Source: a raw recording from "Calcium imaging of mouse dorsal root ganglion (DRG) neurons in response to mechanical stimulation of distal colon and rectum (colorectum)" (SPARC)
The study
Mouse colorectum, spinal nerves and T12 to S1 DRGs were removed together and kept in 32–34 °C Krebs solution. The colorectum was stimulated mechanically (distension, mucosal shear), then chemically, to characterise the sensitivity of its afferents and locate them among the ganglia.

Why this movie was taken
It is one of many recordings, each covering an entire DRG, and was not chosen for what it shows. It films the L1 DRG of mouse 20200910 (saline group) by widefield; the file name indicates graded distension (steps from 15 to 60 mmHg). VGLUT2 sensory neurons express GCaMP6f (brighter when calcium rises); only a small share serve the colon. Left: fluorescence, reduced in size. Right: same field, aligned, rise over baseline relative to surroundings (black none, white 6%), lightly smoothed in space and time; it hides field-wide changes, and focus shifts, movement or drifting debris can light it up. Rings or crescents there during shifts are probably dust. 106 frames, one in 2 of 211 kept, so brief events can be missed. No time stamps, onset times or scale; complete recordings in this series last about 30–35 s.

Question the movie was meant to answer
Do any neurons in this ganglion change their calcium signal during colorectal distension, and if so, where and when?

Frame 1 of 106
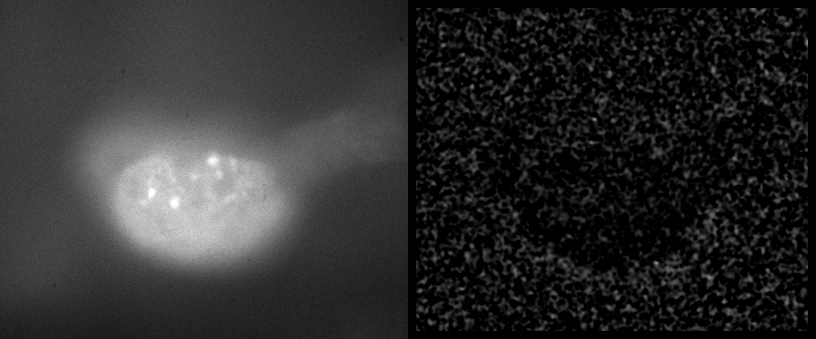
The L1 dorsal root ganglion houses the cell bodies of sensory neurons, each wrapped in satellite glia and sending one axon branch to the periphery and another toward the spinal cord. At this level, a minority of neurons reach the colorectum, known from other work to run mainly through the lumbar splanchnic nerves. Distension should stretch their endings in the gut wall, open mechanically gated channels and set off action potentials. When spikes travel up the axon and invade the soma, voltage-gated calcium channels open, and GCaMP6f in the VGLUT2 neurons brightens within tens to hundreds of milliseconds, then fades over about a second or less once firing stops. Graded pressure therefore tests which cell bodies are wired to the colon and how strongly they are driven.

For now the ganglion appears to be at rest. A few somata stand out from the diffuse glow of its packed, out-of-focus neurons, and a nerve or root extends from one end. Those bright cells may carry more indicator, hold higher resting calcium or be injured; brightness alone does not make them colonic. The rise map shows only noise, finer over the ganglion than in the dim surroundings, with no soma-shaped increase, so no neuron is detectably responding yet.

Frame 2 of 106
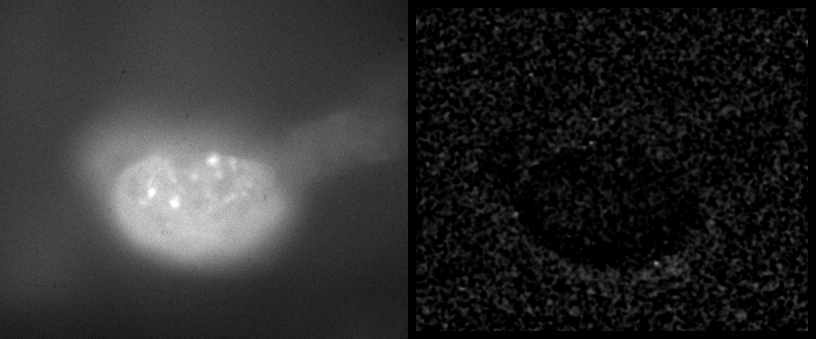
The ganglion stays at rest: over this step, probably about a third of a second, no neuron shows a detectable rise in somatic calcium. The same few bright cell bodies keep their brightness, and the rise map contains no soma-sized spot within the ganglion. Its weaker speckle, inside and outside the tissue alike, is noise settling rather than neurons quieting.

The interval is long enough for a GCaMP6f signal to begin if a colonic afferent had fired a strong burst into its soma. The silence therefore fits a colon not yet distended, or pressure still below the threshold of any L1 afferent in focus. It cannot rule out a few spikes too weak to detect, or firing in neurons deeper in the ganglion. The steadiness of the brightest somata says less than it seems, because their centres are already at the top of the displayed brightness range and a further rise there could be hidden; why they are bright stays open.

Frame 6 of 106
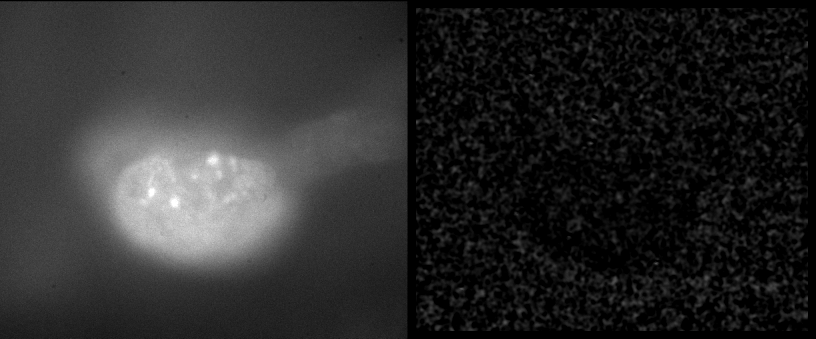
The ganglion is probably receiving the first pull of the stimulus, while its L1 neurons remain quiet for roughly another 1.3 seconds. It holds still at first, then in the last two-thirds of a second begins to slide away from its blurred lower margin, which the dust specks reveal by slipping the opposite way against the aligned tissue. The faint rim around the ganglion and a few pinpoint spots in the rise map fade with this shift, so they follow movement rather than calcium clearing from neurons.

A second recording of the same ganglion, taken at another focus, shifts at the same point after its start, which a chance knock would not do. The colon is still attached through its nerves, so the filling gut is the likeliest source, and this would be the first and lowest pressure step. No cell body brightens as it begins. The quiet before it gives a low background against which a distension response should stand out.

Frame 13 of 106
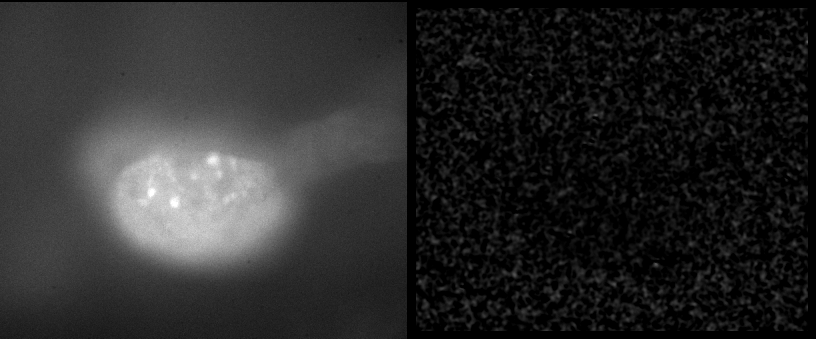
The L1 neurons stay quiet for roughly two more seconds while the ganglion is held in its new position. It creeps slightly further away from its lower margin rather than springing back, as expected if the colon is being kept at a steady pressure; the tiny paired marks in the rise map sit on dust specks and record that offset. No cell body brightens beyond frame-to-frame flicker.

If this is the first step, about 15 mmHg, its silence already says something. In earlier recordings from lumbosacral ganglia, low-threshold muscular afferents answered every pressure in the series, whereas high-threshold ones answered only from 30 mmHg (PMC6513768). No strongly driven low-threshold afferent is therefore in focus here. That would suit L1, because muscular afferents make up only about a tenth of mechanosensitive units in the splanchnic pathway (PMC6288476), and higher-threshold cells may still be waiting for more pressure.

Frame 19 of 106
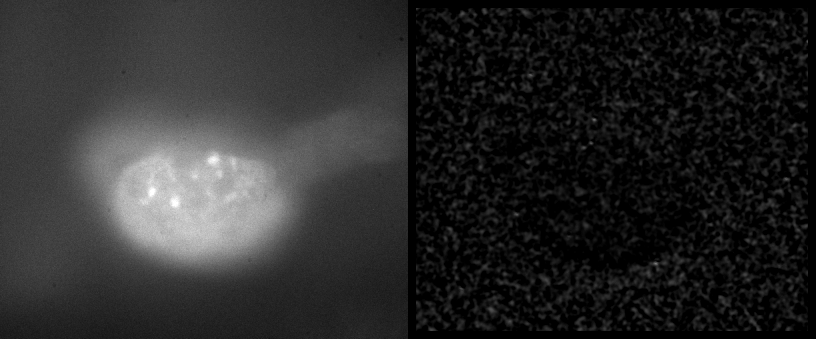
The ganglion is released near the end of this interval, and its L1 neurons remain silent through both the pull and the release, about six seconds into the recording. For most of the time the tissue stays offset, then within a single step of about a third of a second it slides back toward its lower margin. The thin dark band that appears along that margin in the rise map, and the dust-sized specks that rearrange, come from this return; a calcium response would instead fill one cell body.

The offset lasted about four seconds in all, and the second recording of this ganglion returns at the same step. That fits the end of a timed pressure step better than a gut contraction, bath flow or focus drift. In this group's earlier work each pressure was held for about five seconds by computer-controlled valves (PMC6513768). No soma in focus built up calcium during the hold or fired at its release.

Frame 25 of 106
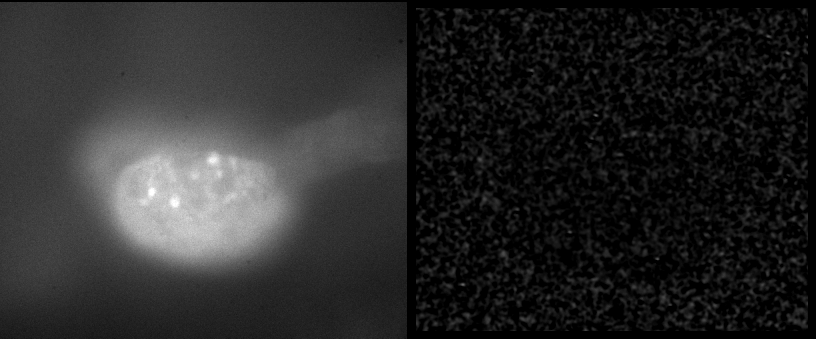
A second pull reaches the ganglion about seven seconds in, and still no L1 neuron in focus responds. The tissue rests near its starting place for about a second and a half, then steps away from its lower margin again within about a third of a second, further than the first time. The dark band along the margin largely disappears with that step and the dust specks slip against the tissue, so the band was an edge mismatch in the rest position rather than neurons losing calcium.

A pause followed by a larger pull in the same direction is what a rising series of pressure steps should do to a ganglion tethered to the gut, and the second recording of this ganglion steps at the same moment. If so, the colon has just gone to the second pressure, about 30 mmHg, which is already noxious for the mouse colorectum. High-threshold afferents would be expected to join from here, but the cell bodies show no rise over these first frames.

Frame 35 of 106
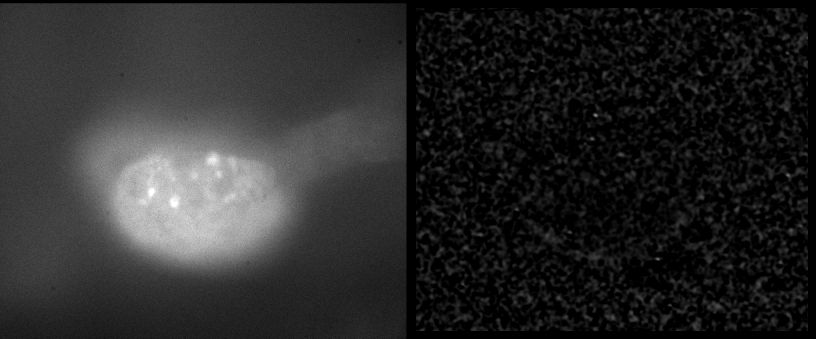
The L1 neurons stay quiet for roughly three more seconds, about eleven seconds into the recording, although the colon is probably being held at its second pressure. The ganglion remains displaced throughout, by about a quarter of a bright soma's width, creeping only slightly further. No cell body in focus develops a lasting rise, so no afferent here is loading its soma with detectable calcium at a pressure expected to recruit both low- and high-threshold endings.

The faint arc that builds along the lower margin, with a darker band just outside, follows this held displacement of the ganglion's blurred edge. Neurons recruited by distension should instead appear as separate soma-sized spots scattered among silent neighbours, because colonic afferents are a minority. A slowly adapting afferent would have fired throughout such a hold, so the silence tells against a strongly driven one in this plane; a few spikes at the onset could still be missed.

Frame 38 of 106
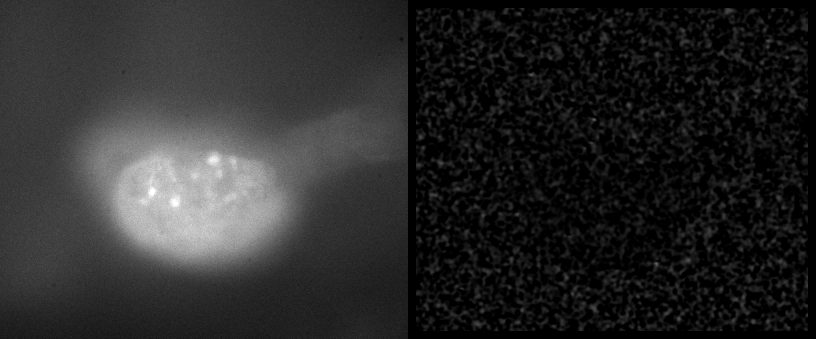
The second pull ends about twelve seconds in, and the L1 neurons are silent across its release. The ganglion holds its offset at first, then slides back toward its lower margin within about a third of a second, with the dust specks stepping the other way against the aligned tissue. The faint arc along that margin and the darker band outside it even out together. Calcium leaving neurons would not also restore the signal in a band outside them.

This hold, like the first, lasted about four seconds and ended in one abrupt step, which fits a valve releasing pressure from the colon. A slowly relaxing gut contraction would more likely let go gradually. In this group's earlier work the bath also contained nifedipine (PMC6513768), which suppresses smooth-muscle contraction, although the drug content here is not stated. No cell body brightens as the pull ends, so there is no off-response in focus.

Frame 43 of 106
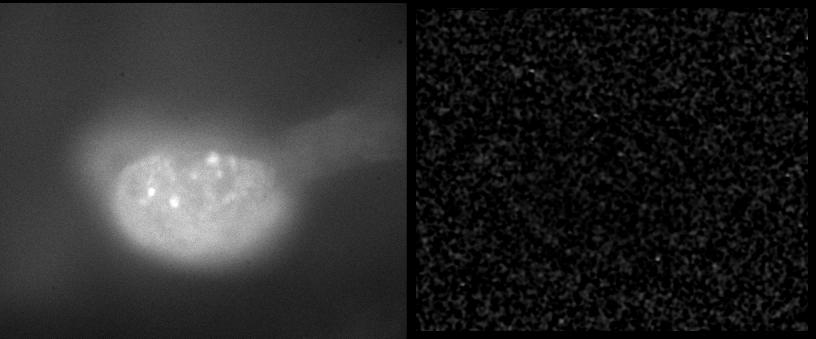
A third and stronger pull reaches the ganglion about thirteen seconds in, and the L1 neurons remain silent as it begins. The tissue rests for about a second and a half, then moves abruptly within the last third of a second, again mainly across its long axis and away from its blurred lower margin, with a smaller component toward the end where the nerve or root leaves. The pinpoints in the rise map jump with the dust specks.

The direction and the length of the pause match the previous pulls, and the second recording of this ganglion moves at the same step. The colon has therefore probably gone to its third pressure, about 45 mmHg. No cell body in focus develops a rise, and the somata hold their brightness through the shift, so the displacement itself evidently does not excite these neurons detectably within this short time.

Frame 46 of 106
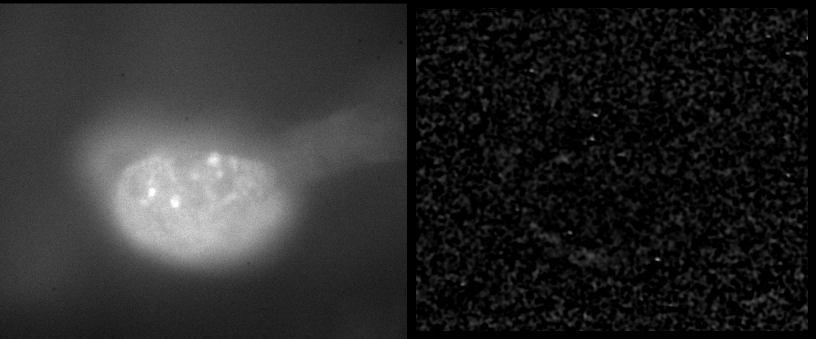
The L1 neurons still show no clear calcium response about fourteen and a half seconds in, roughly a second into the third pull. The ganglion keeps its offset and creeps slightly further away from its lower margin while the dust specks stay put. A brief knock should have sprung back within this second, so the sustained hold supports a colon kept at pressure.

The rise map gains a faint patchy arc along the lower margin and a weaker patch at the upper edge of the focused cells. That upper patch is about as wide as a soma, so a weakly driven neuron has to be considered. It reaches only about one per cent above its surroundings, has no clear cell outline and grows in step with the lower arc, so the sliding or slightly tilting edge explains both more simply. A colonic afferent firing through a noxious step should stand out from its neighbours instead of tracking the ganglion's outline.

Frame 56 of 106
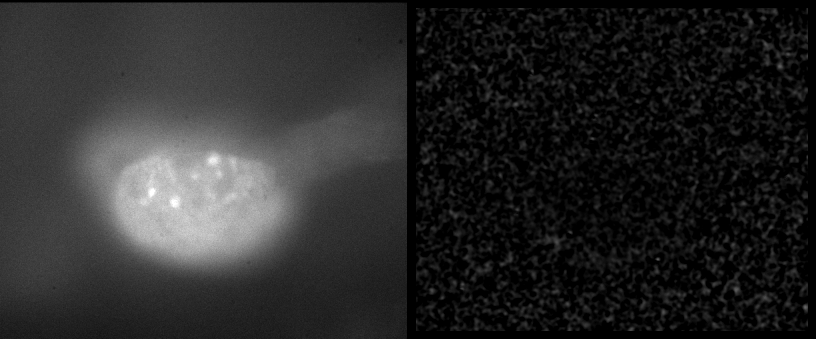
The third pull is held for about three more seconds and then let go, and the L1 neurons remain silent to nearly eighteen seconds. No cell body develops a lasting rise, so a colon probably held at a clearly noxious pressure has not driven any focused soma hard enough to detect.

The arc along the lower margin lengthens and persists while the ganglion is displaced, by about a third of a bright soma's width, then largely vanishes as the tissue starts to slip back within about the last third of a second. The soma-wide patch at the upper edge of the focused cells disappears in the same step. Calcium in a neuron would be expected to clear gradually after a train of spikes, whereas this patch stops when the movement stops, so it is an edge effect. The hold again lasted about four seconds, like the earlier ones, which points to a timed stimulus rather than a contraction or drift.

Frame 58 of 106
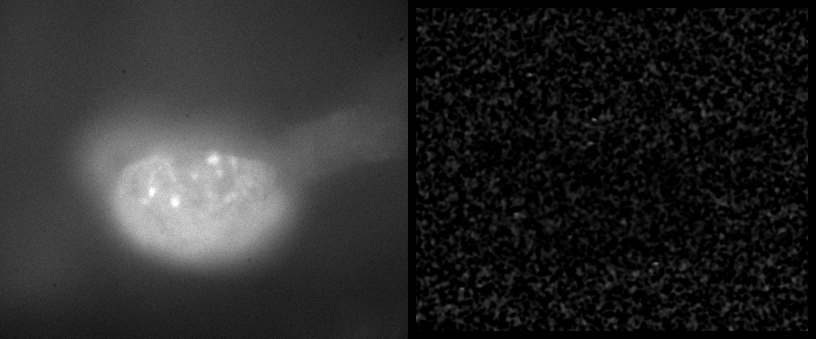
The L1 neurons remain silent over roughly another two-thirds of a second, to about eighteen seconds in. No cell body develops a rise, and the somata keep their level, so the end of the third pull produces no sign of a colonic afferent firing in focus.

The ganglion finishes slipping back toward its lower margin. The dust specks step once against the aligned tissue in the first third of a second, then nearly settle, while the last faint patches along the margin fade into noise. The pinpoints that remain in the rise map are far smaller than a soma and move with that step, so they fit dust.

The ganglion has thus returned close to where it rested between the earlier pulls, as expected if pressure in the colon has been released and the nerves have gone slack. The neurons respond detectably to neither the pull nor its release.

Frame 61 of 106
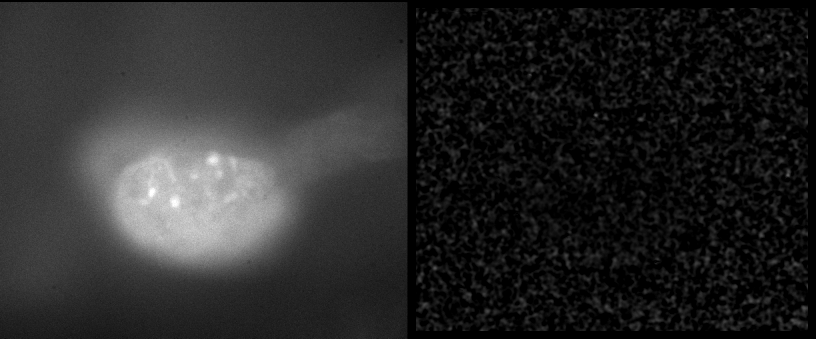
The L1 neurons stay silent for roughly one more second, to about nineteen seconds in. No cell body develops a rise, so the release of the third pull has not been followed by a delayed response, and an afferent discharge at the release strong enough to load a focused soma is unlikely.

The ganglion rests for most of this time, then begins to move once more in the last third of a second. The dust specks step against the aligned tissue as it slides away from its blurred lower margin, in the same direction as the previous pulls and after the same pause of about a second and a half. The second recording of this ganglion starts to move at the same step. This is probably the start of the fourth and highest pressure, about 60 mmHg, and no cell body has responded as it begins.

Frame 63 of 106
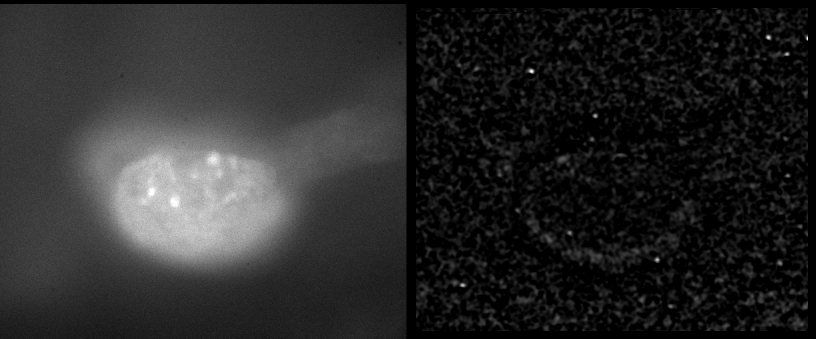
The fourth and largest pull reaches the ganglion nearly twenty seconds in, yet the L1 neurons still show no calcium response. Over this pair of frames the tissue is carried well away from its blurred lower margin and slightly toward the nerve or root, already further than in any earlier pull. If each pull marks a pressure step, the colon should now be at about 60 mmHg, where both low- and high-threshold stretch afferents would be expected to fire.

The arc along the lower margin returns with a darker band outside it, and so does the soma-wide patch at the upper edge of the focused cells. Its reappearance with movement further weakens it as a neuronal candidate. One bright soma gains a thin rising crescent on its upper edge, with a dark patch below; calcium entry should brighten the whole cell body, so this is a slight displacement or focus change.

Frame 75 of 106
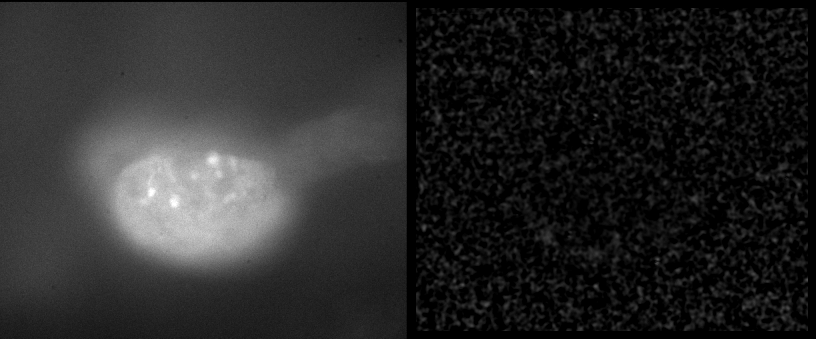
The L1 neurons stay silent through almost the whole of the strongest pull, to about twenty-three seconds in. The ganglion is held for over three seconds, about half a bright soma's width from its resting place, then slides back toward its lower margin at the end. No cell body develops a calcium rise of its own. This is the most telling silence of the recording: the colon is probably at about 60 mmHg, and a focused afferent firing steadily should have loaded its soma.

The lower-margin arc persists and strengthens while the tissue is displaced, and the arc, upper patch, soma crescent and pinpoints nearly all vanish together with the release. A faint soma-wide remnant stays where the arc was brightest, barely above noise, while the tissue has not quite finished returning, so it is probably residual movement.

Four holds of similar length, each larger than the last, match four rising pressure steps. Spontaneous contractions or pulsed bath flow would not be expected to form that staircase.

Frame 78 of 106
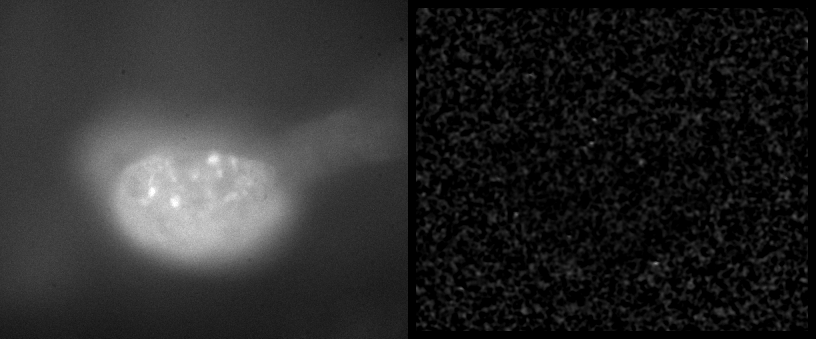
The ganglion finishes returning to rest after the strongest pull, and the L1 neurons give no clear response over roughly one more second, to about twenty-four seconds in. The dust specks step once more against the aligned tissue as it slips back toward its lower margin, and the faint remnant there vanishes.

One small bright soma near the upper edge of the focused cells gains a faint, roughly soma-sized increase. It could be weak calcium entry in a single afferent, but the cell's history argues otherwise: it dimmed by up to about one per cent during the pulls and recovered between them. It now brightens as the ganglion settles, just as it did after earlier releases, and several cell bodies look sharper too. A soma carried slightly out of focus by each pull and brought back on release explains this best. A distension-sensitive afferent should show the opposite sign, brightening under pressure and fading after it.

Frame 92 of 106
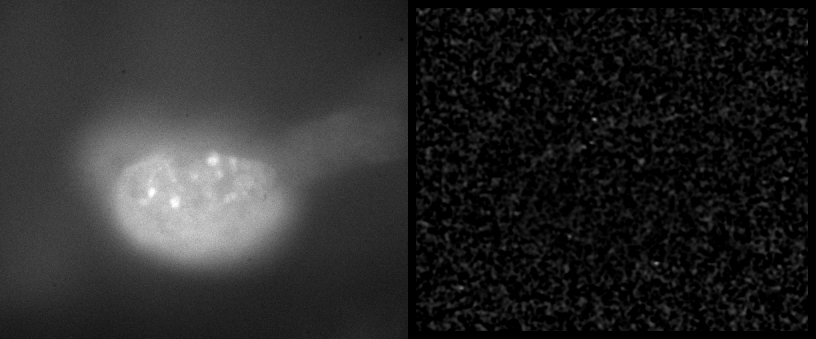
The ganglion settles and its L1 neurons stay quiet over roughly four more seconds, to about twenty-eight seconds in. No further pull arrives, as expected if the fourth pressure was the last of the series. The tissue only creeps slowly back toward its starting position, which probably reflects nerves and gut wall relaxing after the strongest stretch.

The small bright soma near the upper edge of the focused cells keeps its faint increase of about one per cent, flickering near the noise, and does not build. It belongs to the same slow settling: the cell dimmed under each pull and is brightest now that tension is gone. A slight focus change therefore explains it better than afferent firing, although an after-discharge that weak cannot be strictly excluded. A faint patchy arc at the lower margin appears briefly without lasting, and no other cell body develops a rise.

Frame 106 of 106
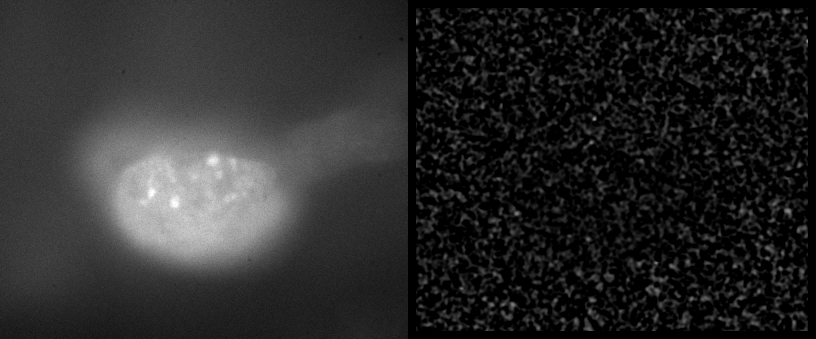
The L1 neurons finish the recording, about thirty-two seconds in, without a clear calcium response. Over roughly the last four and a half seconds the ganglion rests where it began, so the four pulls have been fully undone, and no cell body develops a rise that builds. The small bright soma near the upper edge keeps its faint, flickering increase, as expected of a cell that has settled at a slightly different focus. Across the whole recording the tissue fades by a few per cent, which fits bleaching of the indicator rather than neurons losing calcium together. Speckle strengthens in the final frame inside and outside the tissue alike, so it is noise, probably from less smoothing at the end.

The ganglion therefore shows no convincing distension-driven neuron here, although the pulls on it are good indirect evidence that the colon was distended. Colonic afferents may be absent from this focal plane, or firing too sparsely or briefly to detect; this does not show that L1 lacks colonic input.

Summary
The L1 ganglion houses sensory neuron somata, a minority of which probably serve the colon. Distension should stretch their endings and trigger spikes. Spikes invading a soma open calcium channels, so GCaMP6f brightens that cell body and fades after firing stops.

Over about 32 seconds, no soma showed a convincing rise. The ganglion itself reported the stimulus: it was pulled four times in one direction, mainly across its long axis and away from its blurred lower margin, during frames 5–18, 24–37, 43–55 and 61–74. Each hold lasted about four seconds, with pauses of about a second and a half, and each was larger than the last, from about a fifth to half of a bright soma's width. A second recording of the same ganglion shows the same four pulls at the same frames. This matches the four pressure steps of the protocol, held about five seconds each in earlier work (PMC6513768). A faint arc along the lower margin and a patch at the upper edge followed the pulls and ended with them, which fits displacement. One small bright soma near the upper edge did the opposite, dimming in each pull and recovering after it, most simply a focus change. The tissue also faded by a few per cent, which fits bleaching.

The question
No in-focus neuron convincingly changed its calcium signal, although the colon was very probably distended four times, starting near frame 5. The cell bodies showed no clear soma-shaped increase in any step (for example frames 13, 35, 46 and 63–74) or after the last release (frames 78–106). A sustained rise of about 3% in one focused soma should have been visible, and L6 somata of another mouse, recorded in the same series, rose by several per cent or more in what was probably the same protocol. The movie therefore argues against strong, sustained responses to any of the four pressures among focused L1 neurons. A few spikes, brief events between kept frames, changes at the tops of the brightest somata, which reach the display's ceiling, and neurons out of focus could all be missed. The pressure was not recorded, so step times come from the movement alone.

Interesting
1. The ganglion's displacement grew with each step like a pressure gauge. I am confident of the four pulls and their link to the stimulus, but not of how force travels; tension along the attached nerves is the likeliest route. Gut contractions are a poor explanation, because the pulls recur at the same frames in two recordings and earlier baths contained nifedipine (PMC6513768). Logging pressure and slackening or cutting the nerve would test this.

2. These L1 neurons stayed silent while the colon was probably taken to noxious pressure. Colonic afferents are sparser in thoracolumbar than lumbosacral ganglia (PMC12401814), and muscular stretch afferents are scarce in the splanchnic pathway (PMC6288476), so an empty focal plane is plausible. Volumetric imaging with retrograde tracing from the colon would show whether colonic cells were present and silent.

3. A few somata stayed much brighter than their neighbours. They may hold more indicator or higher resting calcium, or be injured; the reason is a guess. Calcium-independent excitation of GCaMP, a viability dye and a potassium challenge would help separate these.

